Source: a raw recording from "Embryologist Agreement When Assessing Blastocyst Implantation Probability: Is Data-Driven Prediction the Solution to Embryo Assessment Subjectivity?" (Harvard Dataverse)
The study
Embryologists and a data-driven model graded videos of human IVF embryos for implantation probability, to examine how far embryo assessment is subjective. There are no treatment or control groups.

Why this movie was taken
It is one recording of many, collected as material for grading and not chosen for any particular event, so it may be uneventful. It shows one living human embryo in a round culture microwell of a time-lapse incubator (EmbryoScope-type, inferred). Grey is label-free transmitted light at a single focal plane, so parts of the embryo may be out of focus; there are no fluorescent markers. The large ring is the wall of the well. Single panel, 468 frames about 15 min apart (slightly uneven), from 0.7 h to 117.8 h on the instrument's clock; frame 100 = 25.5 h, 200 = 50.6 h, 300 = 75.6 h, 400 = 100.7 h. Clock zero is inferred to be insemination. No stimulus is recorded; insemination method, culture conditions, pixel size, this embryo's grade and its outcome are not given. Compressed video, shrunk to 360 px, corner labels blanked, no registration; abrupt whole-field shifts in position, focus or brightness are probably instrumental.

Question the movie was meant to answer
How does this embryo's appearance change over the recording, and when, as a basis for judging its implantation probability?

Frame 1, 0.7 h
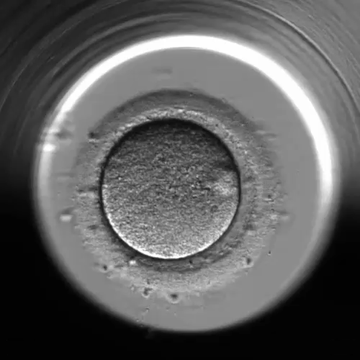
This is a human egg less than an hour after presumed insemination: one large cell enclosed by the zona pellucida, the glycoprotein coat that sperm must cross unless they are injected and that later holds the blastomeres together. In human eggs generally, the fertilising sperm triggers calcium oscillations that release cortical granules, complete meiosis II with extrusion of a second polar body, and lead to two pronuclei within several hours. Maternal RNA and protein drive the first cleavages until the embryonic genome takes over around the four- to eight-cell stage; compaction and a fluid-filled blastocyst normally follow by day 5. The recording tests how far this embryo gets, and on what schedule, as a basis for grading it.

Now the cell is undivided, round and taut, with finely granular cytoplasm and no visible pronuclei, as expected this early. It nearly fills the zona, leaving little perivitelline space, and the speckled outer zone may include remnants of corona cells or attached sperm. A smoother, paler patch lies under the cortex on one side; it could be an organelle-poor region near the meiotic spindle or a trace of injection, but one plane cannot decide. No polar body is clearly resolved, so neither maturity nor fertilisation is established yet.

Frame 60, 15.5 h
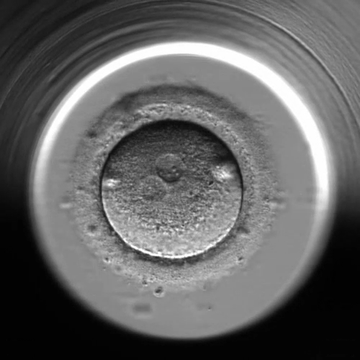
The egg has been fertilised and is now a zygote, with two pronuclei meeting near its centre. Two smooth, organelle-free areas become faintly visible at about 9 h, a usual time in human zygotes (mean 9.1 h in one ICSI series, PMC6955590); one becomes a distinct round pronucleus by 10.5-13 h, then moves inward by 15.5 h to lie against a fainter second one, probably slightly out of focus. In human zygotes, microtubules from the sperm centrosome and dynein draw the pronuclei together. Small round bodies in the clearer pronucleus, gathered toward its partner, are probably nucleolar precursors; DNA replication is likely under way but cannot be seen.

The cytoplasm reorganises too: granules withdraw from part of the cortex and concentrate inward, leaving a smoother rim, consistent with microtubule-driven transport of mitochondria and other organelles.

The original cortical patch persists, making a meiotic spindle an unlikely explanation. A second patch appears on the opposite side between 3.5 and 4.0 h, a time that would suit extrusion of the second polar body, so it could be that body out of focus; but neither patch is identifiable.

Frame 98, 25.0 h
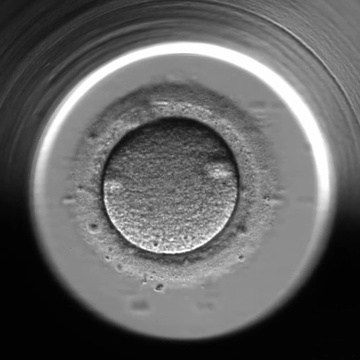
The zygote has entered its first mitosis: both pronuclei are still clear at 22.5 h, fade at 22.8 h and are gone by about 23.0 h, and the cell remains undivided at 25.0 h. The nuclear envelopes have probably broken down under rising CDK1-cyclin B activity, freeing both parental chromosome sets for the spindle, which cannot be seen here. In other human zygotes, cleavage usually follows breakdown by two to three hours (PMC11989818).

Beforehand, the pronuclei stay pressed together while the fainter one shifts around its partner, suggesting that the pair rotates. Nucleolar precursors in the clearer pronucleus line up along the shared border by 20.3-21.8 h. Chromatin is known to cluster with them there, probably pulled by dynein toward the centrosomes, which would ready both genomes for a joint spindle.

Granules spread back into the clear cortex before breakdown, from about 17.5 h, and have nearly refilled it by 21.5-22.5 h. The rim was therefore transient, like the cytoplasmic halo of other human zygotes, whose granules also return to the cortex (PMC8620661). The cell's diameter falls by 4-5% between 20.5 and 25.0 h, possibly through mitotic cortical tension. Both cortical patches persist, still unidentified.

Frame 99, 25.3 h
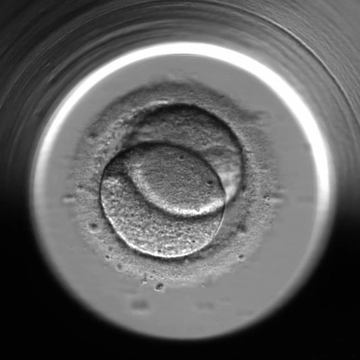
The zygote has completed its first cleavage: one sphere at 25.0 h is two blastomeres at 25.3 h, about 2-2.7 h after pronuclear breakdown. Anaphase probably separated the chromosomes, then RhoA-driven actomyosin constricted a furrow between them; neither spindle nor furrowing was caught, so the visible shape change fits within one frame interval. Complete cytokinesis is likely, though a thin midbody bridge could still join the cells.

The blastomeres look similar in size, with no obvious fragments, suggesting a fairly equal division. Their outlines overlap in a lens shape because one lies partly above the other, so the division plane is tilted to the view; the lens is not a third cell. The pair reaches beyond the zygote's former outline into space beneath the zona, which holds them together. No nuclei are visible yet, as expected so soon after mitosis. The paler areas remain near the cell margins, still unidentified.

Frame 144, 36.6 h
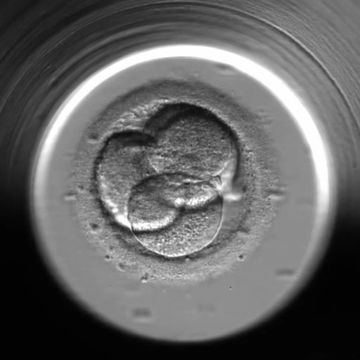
The embryo is partway through its second cleavage: two blastomeres persist through 36.1 h, the lower one divides by 36.3 h, and at 36.6 h three cells are present, the two new daughters and the still undivided upper blastomere. The two-cell stage lasted about 11 h, long enough for DNA replication, a timing typical of human embryos. The doubled contour of the upper cell beneath the zona could be an early shape change or an edge at another depth; it does not establish a fourth cell. The new cells are smaller because cleavage partitions the egg's cytoplasm without growth, and they overlap at different depths. No nuclei are clearly resolved.

Before this division the blastomeres changed little. A small round body sharpened at the edge of their contact by 30.8-34.8 h, where one pale area lay. It is probably a polar body, although a cytoplasmic fragment remains possible. At 36.6 h, blurred pale material near the same place protrudes beside the cells.

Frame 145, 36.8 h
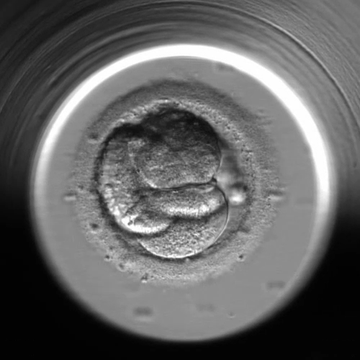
The second cleavage is still under way: the undivided upper blastomere reshapes within about 15 minutes. Its edge pulls in from the zona, opening a gap beside it, while its cortex beneath the zona turns dark and uneven. This is most likely the actomyosin contraction of mitosis, either rounding or the start of cytokinesis, though rolling to another depth could add to it. No furrow is resolved yet, so the embryo still shows three cells. The zona stays in place, so this is not image drift.

The upper blastomere and its neighbour now meet along a broader, straighter boundary, where at 36.6 h rounded outlines overlapped. Relaxing mitotic tension in the newly formed daughter and E-cadherin adhesion could flatten such a contact, but a changed viewing angle could look similar; this is far too early for compaction.

The pale material beside the cells now includes a small, blurred round body in the perivitelline space, probably a polar body, possibly a fragment.

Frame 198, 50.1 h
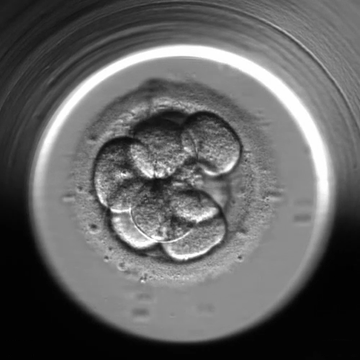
The embryo has gone through most or all of its third cleavage and now has roughly seven or eight smaller blastomeres; overlap prevents an exact count. First the second round finishes: a boundary bisects the upper blastomere by 37.1 h, making four cells about 0.8 h after the lower one divided. By 39.1 h they settle into three clear outlines, with the fourth cell largely hidden behind the upper one, and change little through 47.1 h, an interphase probably used for DNA replication.

Between 47.3 and 48.8 h new boundaries cross the former cells one after another, the upper pair first, so they entered mitosis close together, about 10 h after the previous round. At 50.1 h the rounded, mostly separate outlines and central gap show no compaction. Embryonic genome activation is typically rising around this stage, but cannot be seen here.

A smooth, pale body with small round inclusions appears beside the lower cells at 47.6 h, as the left blastomere divides, and persists. It lacks the blastomeres' granularity, so it may be an organelle-poor fragment or bleb, or a blastomere out of focus.

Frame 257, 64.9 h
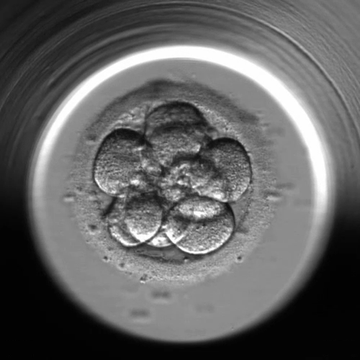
The embryo has begun its fourth cleavage after a long pause at roughly the eight-cell stage. From 52.6 to 63.4 h the blastomeres keep nearly the same outlines, so most were probably in interphase, replicating DNA; in human embryos the major wave of genome activation falls around this stage, though nothing here reports it. The only early change comes by 52.6 h, when one blastomere settles toward the gap beside its neighbour, probably through adhesion and relaxing after mitosis.

The cell at the top of the group starts to reshape at 63.9-64.1 h, and by 64.9 h a new boundary crosses it. In the latest frame only, smaller rounded outlines stand in place of the large lower cell and the pale crescent beneath it; they could be daughters, or the same cells deforming as they round. Several flanking cells look much as before, so division is asynchronous. The count may exceed eight, but overlap prevents a firm number.

Small irregular bodies now crowd the centre. They could be cytoplasmic fragments shed during cytokinesis, surface blebs or partly hidden daughters. Cell outlines remain rounded, so compaction has not begun. The pale body's identity remains unresolved.

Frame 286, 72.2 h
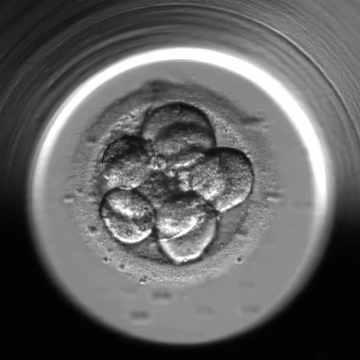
The embryo continues its asynchronous fourth cleavage, then mainly rearranges. The lower outlines that looked split at 64.9 h do not stay so: by 65.6 h one large rounded cell lies there beside a ragged, pale one, so much of that change was probably deformation or rolling, not a clear division. The large blastomere on the left flank, whole at 64.9 h, shows a boundary across its lower part by 66.1 h; two overlapping rounded outlines replace it by 66.9 h, indicating that it divided. The cells below it reshape over the same period and settle into a compact overlapping pair by 69.7 h. The count is probably around ten, though overlap still hides cells.

From about 70 h change is slower. The lower-right pair shifts toward the bottom of the group by 70.9-72.2 h, opening perivitelline space where it had been. Changing adhesion and relaxing cortical tension after mitosis could drive this, but passive rolling is also possible.

The crowded small bodies in the centre are fewer or hidden, so some may have been transient blebs; a few persist, probably fragments. The shifted cells now overlap the pale body's position, leaving its fate unclear. Outlines remain distinct, so compaction is not yet evident.

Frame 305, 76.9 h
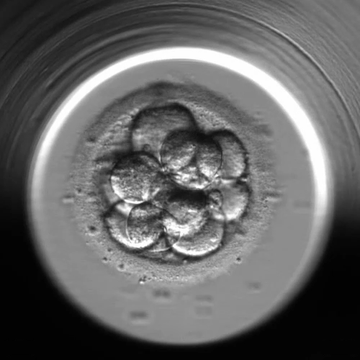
The embryo has resumed asynchronous cleavage after a quiet spell: its cells mostly settle and overlap more until 74.4 h, then several change quickly. The large right-flank outline is still whole at 74.4 h. By 75.4 h two smaller rounded cells lie there, so a blastomere probably divided within that hour. The lower one is smooth and pale, so it could instead be a cell newly exposed or out of focus.

Among the lower cells, a large, thin-edged circle is already outlined by about 74 h and persists to 75.4 h. By 75.6 h, a single frame later, a circle about two-thirds as wide has replaced it, and new boundaries cross that area by 76.2 h; this fits mitotic rounding followed by cytokinesis, though rolling could mimic it. The cell count is probably about a dozen, with some cells hidden. The lens between the upper-centre and right cells looks like overlap, not another cell.

The daughters spread into former perivitelline space as neighbours shift. Contacts remain rounded and outlines sharp, so E-cadherin- and actomyosin-driven compaction is still not evident. A small body beside the pale cell is probably a fragment or polar body.

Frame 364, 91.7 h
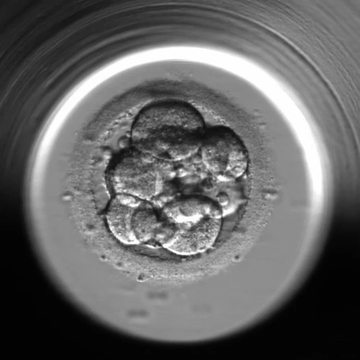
The embryo shows one more burst of change, then stalls as a loose group of rounded blastomeres for about 12 h. Between 76.9 and 77.4 h the two round upper-centre outlines break into several smaller ones wedged between the top and right cells. That is fast enough for a division with shed blebs or fragments, though rolling could also have exposed smaller cells. By 80.7 h most of these small outlines have sunk from view or merged into a broad upper-centre cell beneath the top cell, so the number of new cells is uncertain.

From about 79.5 h the arrangement is nearly stable. By 89.2-91.7 h the left cell's inner edge blurs as it extends toward the centre, perhaps E-cadherin adhesion flattening local contacts, although focus or overlap could look similar. In one ICSI series, embryos that reached the blastocyst stage had compacted by 90 h on average (PMC6955590); this one still has scalloped outlines and a central gap, so compaction is at best partial and possibly delayed.

Small round bodies become distinct in the gap, on the pale cell and in the perivitelline space by 91.7 h, probably fragments or blebs. The pale cell looks more angular, but its health is uncertain. No blastocyst cavity is evident.

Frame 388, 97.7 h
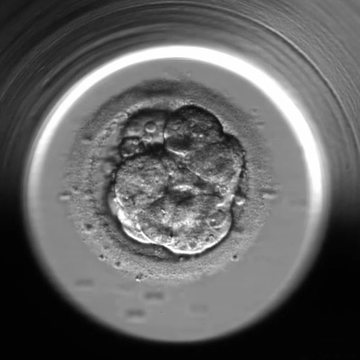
The embryo ends its stall with a burst of probable cleavage and then begins to compact, late but rapidly. Little changes until 93.7 h. By 94.7 h new boundaries appear between the top and left cells, and by 95.7 h smaller outlines replace both large cells, suggesting that they divided, although rolling contributes.

From 96.7 to 97.7 h the left and lower blastomeres flatten together. Their scalloped edges become one smoother contour, internal boundaries fade and the central gap shrinks to a slit. In human embryos, rising actomyosin tension at the cell-medium surface, with E-cadherin holding contacts, drives this change; it prepares the outer cells to polarise and seal as trophectoderm.

Compaction is partial. At the top, a rounded cell, a smooth pale compartment with small round inclusions and a smaller body remain outside the mass. The pale compartment could be a bleb, a fragment or a degenerating cell; its position outside the mass argues against a blastocyst cavity. Excluded cells may contribute little to later development.

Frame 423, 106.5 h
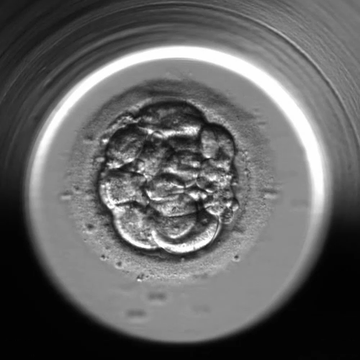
The embryo completes compaction, then its cells become distinct again, probably as it divides and starts to form fluid pockets. By 99.2-100.7 h the top cell flattens into the mass, so its exclusion was temporary; the pale compartment also disappears, perhaps covered or resorbed. By 102.0 h internal boundaries are almost invisible and a smoother contour encloses a nearly continuous morula, consistent with strong E-cadherin contacts and outer-surface tension. Small bodies stay outside it, probably fragments.

At 102.5 h, within about 15 minutes, a rounded, thin-edged cell bulges from the bottom of the mass with a clear pale area beside it, most simply an outer cell rounding up for mitosis or loosening its contacts. Boundaries return elsewhere through 105.0 h. By 106.5 h many smaller cells bulge outward, with sharp contacts between them, and a pale crescent edges the bottom. Mitotic rounding could loosen contacts, while Na+/K+-ATPase-driven fluid transport could open spaces between cells. The pale crescent may be an early cavity, a vacuole or a clear cell. The embryo has not clearly enlarged and shows no single blastocoel, so decompaction without cavitation remains possible.

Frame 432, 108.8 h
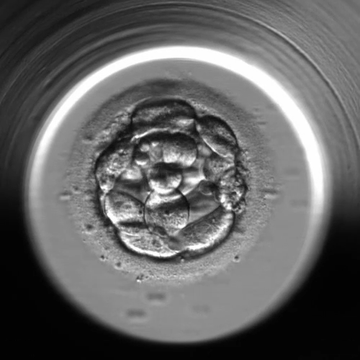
The embryo is beginning to cavitate, turning from a morula into an early blastocyst. Clear, smooth spaces open first between the lower central cell and its right-hand neighbours around 107.0-107.5 h, widen by 108.0-108.5 h, and appear on the left too by 108.8 h. They probably fill as Na+/K+-ATPase drives ions, and water follows through aquaporins, while tight junctions between outer cells limit leakage; none of these molecules is visible here. The spaces could be merging, but overlap hides their connections.

As fluid parts the contacts, the lower-right and upper-right outer cells become elongated and curved around the cavity, as early trophectoderm would. A column of rounded cells remains across the middle; some may be future inner cell mass, others outer cells seen face-on. The embryo has widened by several per cent, with no obvious zona thinning. The knobbly, granular mass on the right lies in line with the outer wall, so it is probably an outer cell with small blebs or fragments attached.

Decompaction without cavitation now looks unlikely, and the earlier pale crescent was probably the edge of a flattening outer cell.

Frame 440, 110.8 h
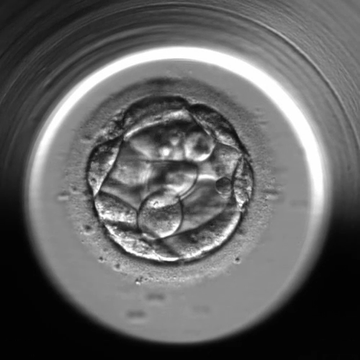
The early blastocyst is expanding: fluid spaces on both sides of the central column widen steadily and increasingly look like one blastocoel, though thin boundaries still cross it. These could be stretched contacts or edges of outer cells lying above or below the focal plane. Continued ion-driven water entry behind tight junctions probably raises luminal pressure, stretching the wall.

The outer cells respond by thinning: the left and top cells flatten, and the contour becomes rounder and roughly a tenth wider. The zona's outer edge barely moves, so the embryo is mainly filling perivitelline space.

On the right, the knobbly outer cell smooths by 109.8 h into a granular lens in the wall, as stretching would produce. A small dark sphere beside it remains unidentified.

The middle central cell broadens and loses its round outline, while the lower central and upper-right cells stay round. These may include inner cell mass precursors, but no compact cluster has formed.

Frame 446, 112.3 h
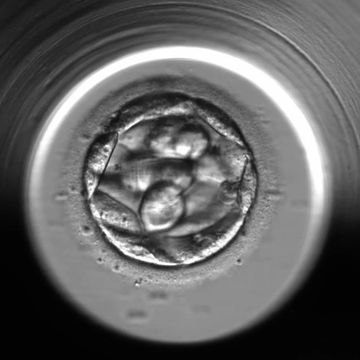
The blastocyst keeps expanding, more slowly than before: its contour rounds out and widens by about 4-5% in 1.5 h. The zona itself now widens by about 2%, so the embryo has nearly filled the perivitelline space and is starting to push its coat outward. The outer cells carry the stretch, with the left and top cells thinning and their inner edges pulled nearly straight, as expected if luminal pressure tensions a sealed early trophectoderm.

The inner cells rearrange more. The round upper-right cell loses its separate outline by 111.5 h and joins neighbouring material in a lobed cluster by 112.0 h. Adhesion gathering inner cell mass precursors could explain this, but division or overlap could too. The lower central cell becomes oval, pulls slightly away from the bottom wall and overlaps the middle cell more. The cells are still not one compact inner cell mass.

The small dark sphere on the right becomes at least two small bodies from 111.5 h, pressed against the wall. They are probably fragments or debris from a dying cell, either splitting or newly exposed.

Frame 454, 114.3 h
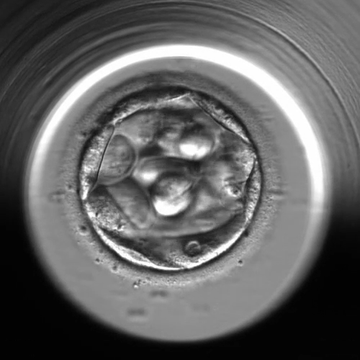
The blastocyst keeps expanding at much the same rate, close to 3% in diameter per hour, and its inner contacts abruptly rearrange. The contour widens by about 6% in 2 h and the zona by nearly 3%, narrowing the band out to the zona's outer edge, so luminal pressure is probably stretching the zona and beginning to thin it.

At 112.5 h the middle cell still seems to extend toward the left wall. By 113.0 h that link is gone, and two smooth, adjoining profiles occupy the space, then enlarge through 114.3 h. They could be daughters of a rapid division flattening against the wall, but bulging trophectoderm seen face-on or fluid compartments released by a broken contact remain possible; no mitosis is seen.

The lower central cell rounds up, loses its broad contact with the lower-left wall cell and shifts inward over the middle cell. Adhesion between inner cell mass precursors could draw them together, but overlap could look similar; the upper cluster remains separate. A small sphere becomes distinct by the bottom wall, probably a fragment or vacuole.

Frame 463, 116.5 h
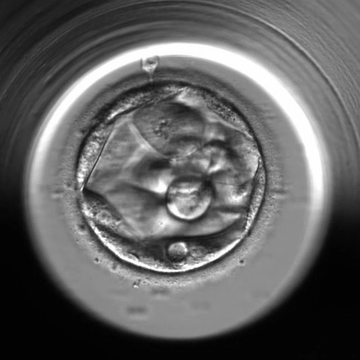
The blastocyst reaches its largest size and its expansion levels off, while something pushes out through the zona. The contour widens by about 3% until 115.3 h, with the zona stretching about 1%; over the next 1.2 h neither grows measurably. A tiny bleb appears outside the coat at the top by 114.5 h, swells until about 115.5 h, then barely changes, joined by a thin stalk. Luminal pressure may be squeezing a trophectoderm protrusion, or fluid and debris, through a narrow channel. An ICSI puncture is one possible origin, but the insemination method is unknown. The plateau could reflect resistance from the stretched zona, or a small leak. The bleb could precede hatching, though the main contour is still inside and shows no collapse.

The rounded profile by the left wall flattens into a polygon by 115.5 h, sharing straight, taut borders with its neighbours. That favours spreading trophectoderm cells seen face-on over free fluid compartments. A large oval outline with clustered granules appears beneath the top wall between 116.0 and 116.5 h, perhaps a similar cell rounding or bulging.

The middle cell draws in by 115.0 h, then becomes angular again, as if pulled by its contacts. The lower central cell becomes sharply round, through mitotic rounding, loss of contacts or a change in depth. No compact inner cell mass is evident.

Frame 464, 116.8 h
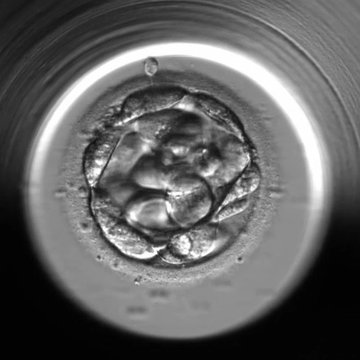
The blastocyst partly collapses within about 15 minutes. Its contour shrinks by roughly 7% in diameter, or about a fifth in volume if nearly spherical, too fast for cell loss or division to explain. Blastocoel fluid has probably escaped through a brief failure of tight junctions, possibly where pressure or a dividing cell strained the wall; actomyosin contraction could help expel it. The leak itself is not visible.

As tension falls, the stretched trophectoderm cells recoil into thicker, bulging profiles with notches between them. Perivitelline space reopens, especially at the upper left and lower right, while the zona draws in only slightly, supporting the idea that the embryo had been pressing on it. The bleb outside stays put on its thin stalk, so hatching has not advanced.

The large oval beneath the top wall loses its smooth outline, while two rounded profiles crowd together below the middle cell. Reduced space could explain this without inner cell mass compaction or new cells.

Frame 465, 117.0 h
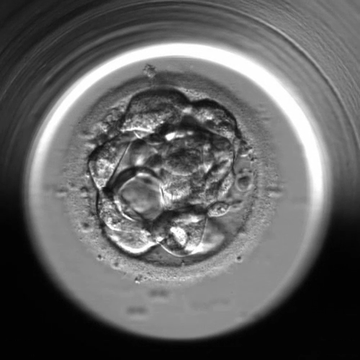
The blastocyst keeps collapsing, so the previous frame caught only the start of this episode. The wall shrinks by roughly another tenth in average diameter within about 15 minutes, most strongly on the right, where it pulls away from a nearly stationary zona. Continued fluid loss, perhaps aided by actomyosin contraction, best explains this. As wall tension falls, the trophectoderm cells thicken and bulge, with deeper notches between them.

The bleb outside the zona also shrivels from a smooth sphere to a small, granular remnant. It was therefore probably fluid-filled, and may have been inflated through its stalk by blastocoel pressure; local rupture is also possible. My earlier statement that it stayed put described only the first step.

Inside, granular cells crowd together right of centre beside one large, smooth round profile, either a swollen cell or a residual fluid pocket. This crowding does not establish an inner cell mass. A round body and a small, tailed granular one now lie in the reopened right perivitelline space, probably fragments or excluded cells left behind as the wall retracted.

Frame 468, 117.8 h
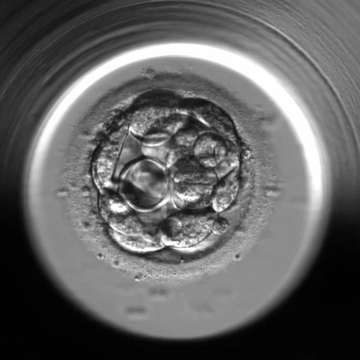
The collapse stops and the early blastocyst probably reseals and begins to recover, though its overall diameter has hardly changed. The lower-right wall draws in further by 117.3 h; then the right wall moves back toward the zona, notches become shallower and the contour rounds. Clear spaces reopen among the inner cells from 117.3 h and widen by 117.8 h, consistent with restored tight junctions and renewed ion-driven water entry. Relaxing actomyosin or spreading cells could also contribute.

The smooth profile becomes a sharp circle by 117.3 h and keeps its size as fluid opens around it. That argues against simple residual blastocoel; a swollen cell or membrane-bound vesicle is more likely. Beside it, granular cells separate into rounded outlines; a line across the central one could be division or overlap. They may include inner cell mass precursors, but no compact cluster is established.

Outside the zona, the bleb remnant fades without reinflating. The recording ends with the embryo unhatched and full re-expansion untested.

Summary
A fertilised human egg divides its stored cytoplasm into smaller cells, seals them into an epithelium, and pumps fluid inward to become a blastocyst. Here two pronuclei appeared at about 9 h, met by 15.5 h and disappeared between 22.5 and 23.0 h. Cleavage gave two cells at 25.3 h, three at 36.3 h, four by 37.1 h, and about seven or eight between 47.3 and 50.1 h. Asynchronous divisions followed from about 64 to 77.4 h, then the loose blastomeres stalled from about 79.5 to 93.7 h. After a burst of probable divisions, the embryo compacted between 96.7 and 102.0 h, presumably through cadherin adhesion and cortical tension. From 102.5 h its cells became distinct again, and fluid spaces opened from 107.0 h. Ion-driven water entry probably stretched the outer cells into thin trophectoderm, enlarging the blastocyst until about 115.3 h and then holding it steady to 116.5 h. It then lost about a fifth of its diameter, close to half its volume, within about half an hour, probably by leaking fluid, and showed only early signs of recovery by 117.8 h. It remained unhatched, with no compact inner cell mass established.

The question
The movie answers the descriptive part clearly: it shows how appearance changed and roughly when. Favourable evidence includes two pronuclei (15.5 h), ordinary early cleavage timings, apparently similar first blastomeres (25.3 h), a synchronous four-cell division, and a cavity with stretched outer cells (112.3 h). Less favourable are persistent small bodies, probably fragments; loose cells at 91.7 h; compaction completed only by 102.0 h, later than the 94.9 h cut-off linked to pregnancy in one ICSI series (PMC6955590); poorly organised inner cells; and late collapse (116.8-117.3 h), which other studies link to lower pregnancy and euploidy rates (PMC10546075).

It answers the implantation question only partly. I would judge the potential as intermediate, with low confidence: no grade, chromosome status or outcome is given, clock zero is inferred, one focal plane hides cells, and recording ends before re-expansion.

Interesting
1. A bleb outside the zona swelled from 114.5 h, expansion stopped once it was full at about 115.3 h, and it shrivelled at 117.0 h as the blastocyst collapsed. A channel may have connected it hydraulically to the cavity, perhaps even contributing to leakage. The coincidence is clear; the connection is moderately likely. Multi-plane imaging with an extracellular dye and a membrane marker, in donated embryos, could test it.

2. Compaction followed a probable division burst after a long stall, and an apparently excluded top cell then joined the mass. Delayed contractility or adhesion, or a cell-cycle checkpoint, could explain the delay. I am fairly sure of the sequence, not its cause. Nuclear tracking, E-cadherin and myosin imaging, and inhibitor timing could distinguish these.

3. A large, smooth sphere kept its size while fluid opened around it (117.3-117.8 h). It could be a swollen, dying cell or a membrane-bound vesicle; my confidence is low. DNA, membrane and viability dyes, with NANOG and GATA3 staining of neighbouring cells, would help resolve it and the inner lineage.

